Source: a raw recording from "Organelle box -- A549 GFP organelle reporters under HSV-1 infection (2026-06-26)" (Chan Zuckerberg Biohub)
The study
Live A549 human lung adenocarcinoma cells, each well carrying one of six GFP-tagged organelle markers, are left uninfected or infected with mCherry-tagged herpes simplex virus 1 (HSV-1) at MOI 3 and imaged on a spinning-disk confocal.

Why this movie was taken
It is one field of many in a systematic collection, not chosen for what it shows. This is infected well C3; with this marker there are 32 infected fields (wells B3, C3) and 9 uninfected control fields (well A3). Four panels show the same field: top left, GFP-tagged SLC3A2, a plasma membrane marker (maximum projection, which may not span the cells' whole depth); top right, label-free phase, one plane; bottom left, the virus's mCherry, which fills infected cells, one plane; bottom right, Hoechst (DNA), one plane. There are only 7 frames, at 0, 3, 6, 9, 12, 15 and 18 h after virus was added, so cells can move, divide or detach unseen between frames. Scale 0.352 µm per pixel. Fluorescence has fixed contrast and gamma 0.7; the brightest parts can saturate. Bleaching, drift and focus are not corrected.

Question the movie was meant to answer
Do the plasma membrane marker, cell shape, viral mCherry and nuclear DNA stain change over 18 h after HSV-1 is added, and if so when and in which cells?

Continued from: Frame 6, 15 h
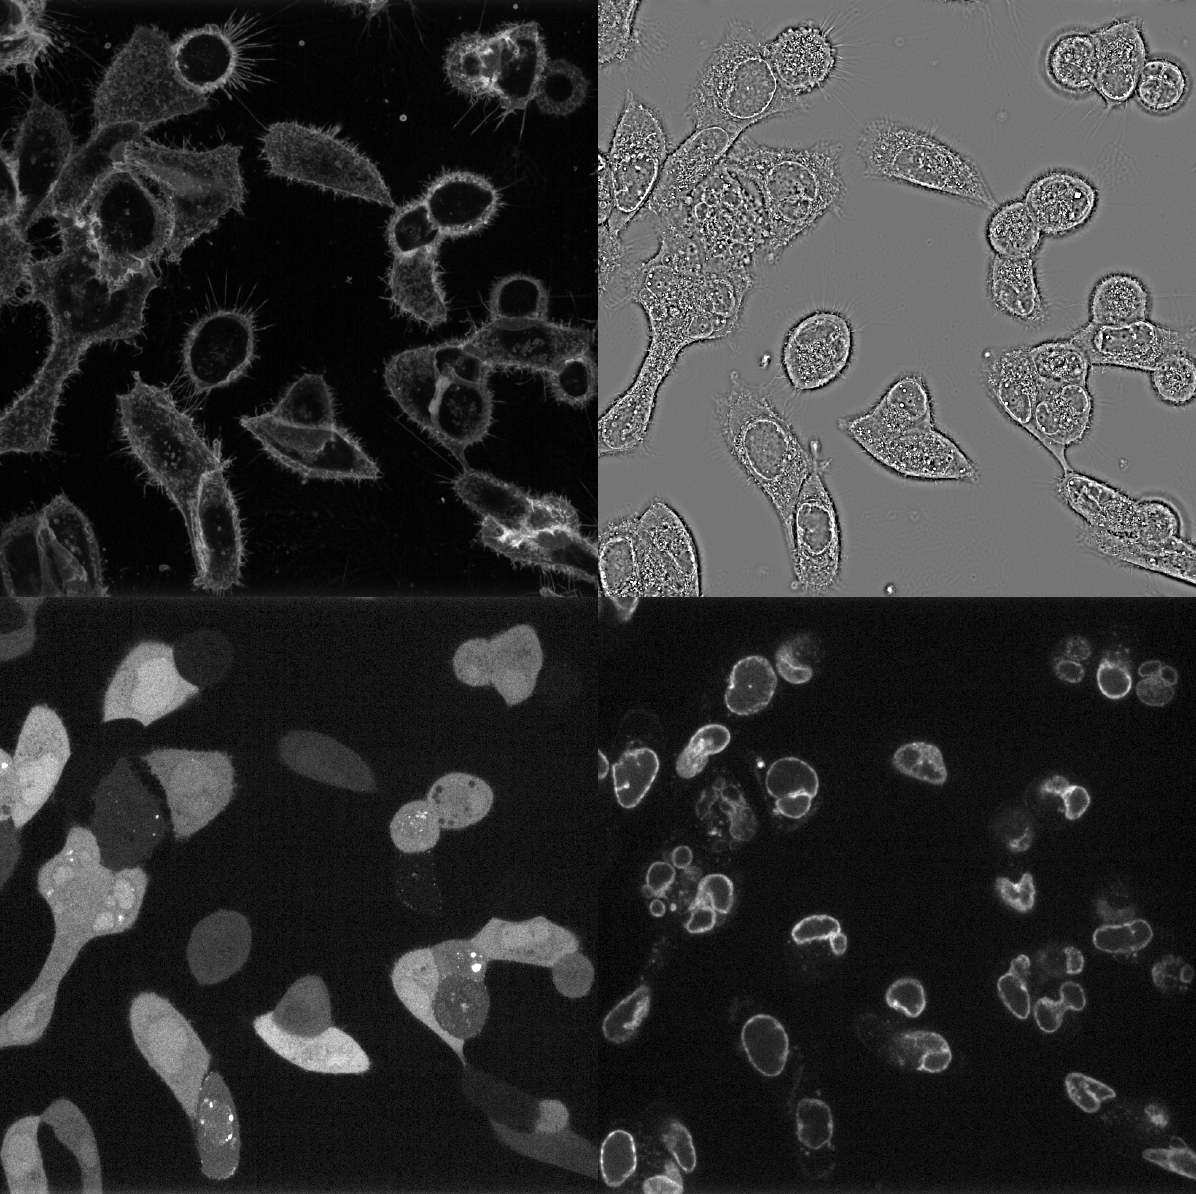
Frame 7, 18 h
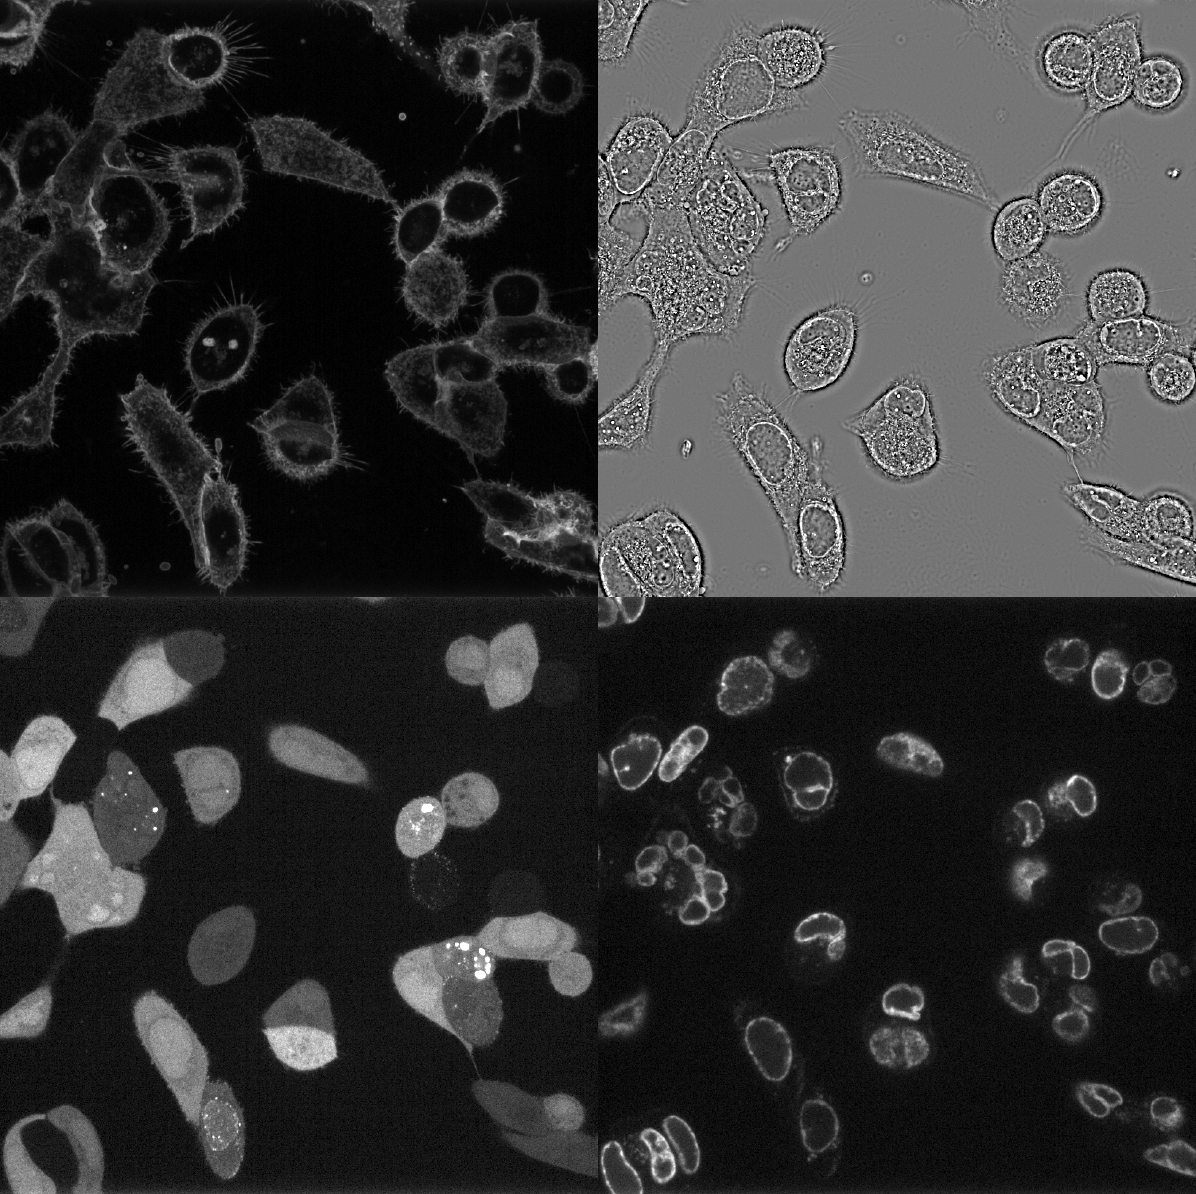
Infection has reached most cells still in view, though reporter and nuclear change remain out of step. The upper spindle cell brightens strongly while its nucleus is patchy rather than hollow. The cell that rounded while mCherry-dark at 15 h is now faintly positive, so contraction again came first. A nearby round cell still shows only surface-associated mCherry dots, perhaps bound virus or debris. The wedged cell in the upper-left cluster and one between the bottom-left pair stay barely above background, and the upper-right cell with lobed DNA is only faint; they may be late, abortive or uninfected.

Late infected cells are still contracting: the right-hand polygonal cell in the upper-left cluster has shrunk, leaving retraction fibres, and the lower-central bright cell has pulled in its tapered ends. mCherry globules enlarge in two right-hand cells, favouring progressive accumulation in aggregates or lysosomes. The multinucleate cell's neck has narrowed to about 8 µm and mostly left the mCherry plane, but SLC3A2 shows it continuous and mCherry still matches at both ends, so shared cytoplasm remains plausible.

SLC3A2 still outlines cells but more weakly: rim signal is about 30% below 12 h at similar covered area, and the shape-stable club cell dims by about a quarter. Uninfected fields show no such steady fall, so bleaching is unlikely. Host shutoff or removal from the surface could contribute. Bright internal patches in the central cell may be internalised marker or folded membrane.

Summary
HSV-1 turns the nucleus into a site of viral DNA replication, and these A549 cells entered that programme on separate clocks. At 0 h most were spread, with SLC3A2 along their contacts and no mCherry. By 3 h many had retracted, leaving tethers, before any reporter was detectable. At 6 h a minority expressed weak mCherry, and some of their nuclei showed a Hoechst rim around a dim interior, which fits replication compartments displacing host chromatin. Expression reached about half the field by 9 h and most cells by 18 h, with a few still dark or faint.

Early expressers generally brightened with time, but neighbours stayed unequal. The central cell contracted first, then displaced its chromatin, then brightened. Contraction was partly reversible: the upper-left spindle cell re-spread by 12 h, then shrank again by 18 h. SLC3A2 stayed on cell surfaces through the early shape change, but its rim signal fell about 30% between 12 and 18 h.

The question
Largely answered for timing. mCherry: none at 0–3 h, a minority at 6 h, about half at 9 h, most by 18 h. Hoechst changes from filled to rimmed or crescent nuclei in many cells from 6 h, most clearly at 9–18 h, although focus shifts and some nuclei stay patchy. Shape changes by 3 h in mCherry-dark cells; other fields from both infected wells do the same, while three uninfected fields spread and divide, so retraction goes with virus exposure, though one control well cannot exclude inoculum effects. SLC3A2 first rearranges, then weakens late at nearly constant covered area, in this and two other infected fields but not consistently in controls; the projection still limits any statement about total amount. Other work reports CD98 heavy chain recruited to the nuclear membrane (PMC8146395); no clear nuclear SLC3A2 rim appears here, but a projection is a weak test. Detached cells could be missed.

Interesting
1. Several cells, including the central one, contracted before detectable mCherry, and uninfected cells did not retract this way. This could reflect entry, tegument or immediate-early proteins, or the inoculum. The order is fairly secure; the mechanism is not. Compare UV-inactivated virus and mock inoculum, imaging every 10 minutes alongside an ICP4 reporter.

2. Touching cells kept sharply different mCherry levels, as in the lower-central pair at 15–18 h, with SLC3A2 between them, whereas the multinucleate cell and the lower cell joined by a neck reached matching levels. The first are probably not freely mixed; the second may share cytoplasm. Onset can differ by more than 3 h between cells even at MOI 5 (PMC5671993), and nearly dark cells could be abortive. Count incoming genomes by FISH, relate them to onset and cell-cycle stage, and photobleach across the neck.

3. SLC3A2 dimmed late, even in a club-shaped cell that barely changed shape. Reduced synthesis or surface removal could cause it; HSV-1 pUL56 lowers some surface proteins (PMC7539533), but whether SLC3A2 is a target is unknown here. I am fairly confident of the fall, unsure of its cause. Test with full-depth stacks and surface antibody labelling.

4. mCherry globules enlarged in two right-hand cells while most neighbours stayed diffuse. They could be aggregates, reporter in lysosomes or engulfed infected debris. Growth is moderately certain, identity unknown. Test with LAMP1 and capsid staining, and bafilomycin.

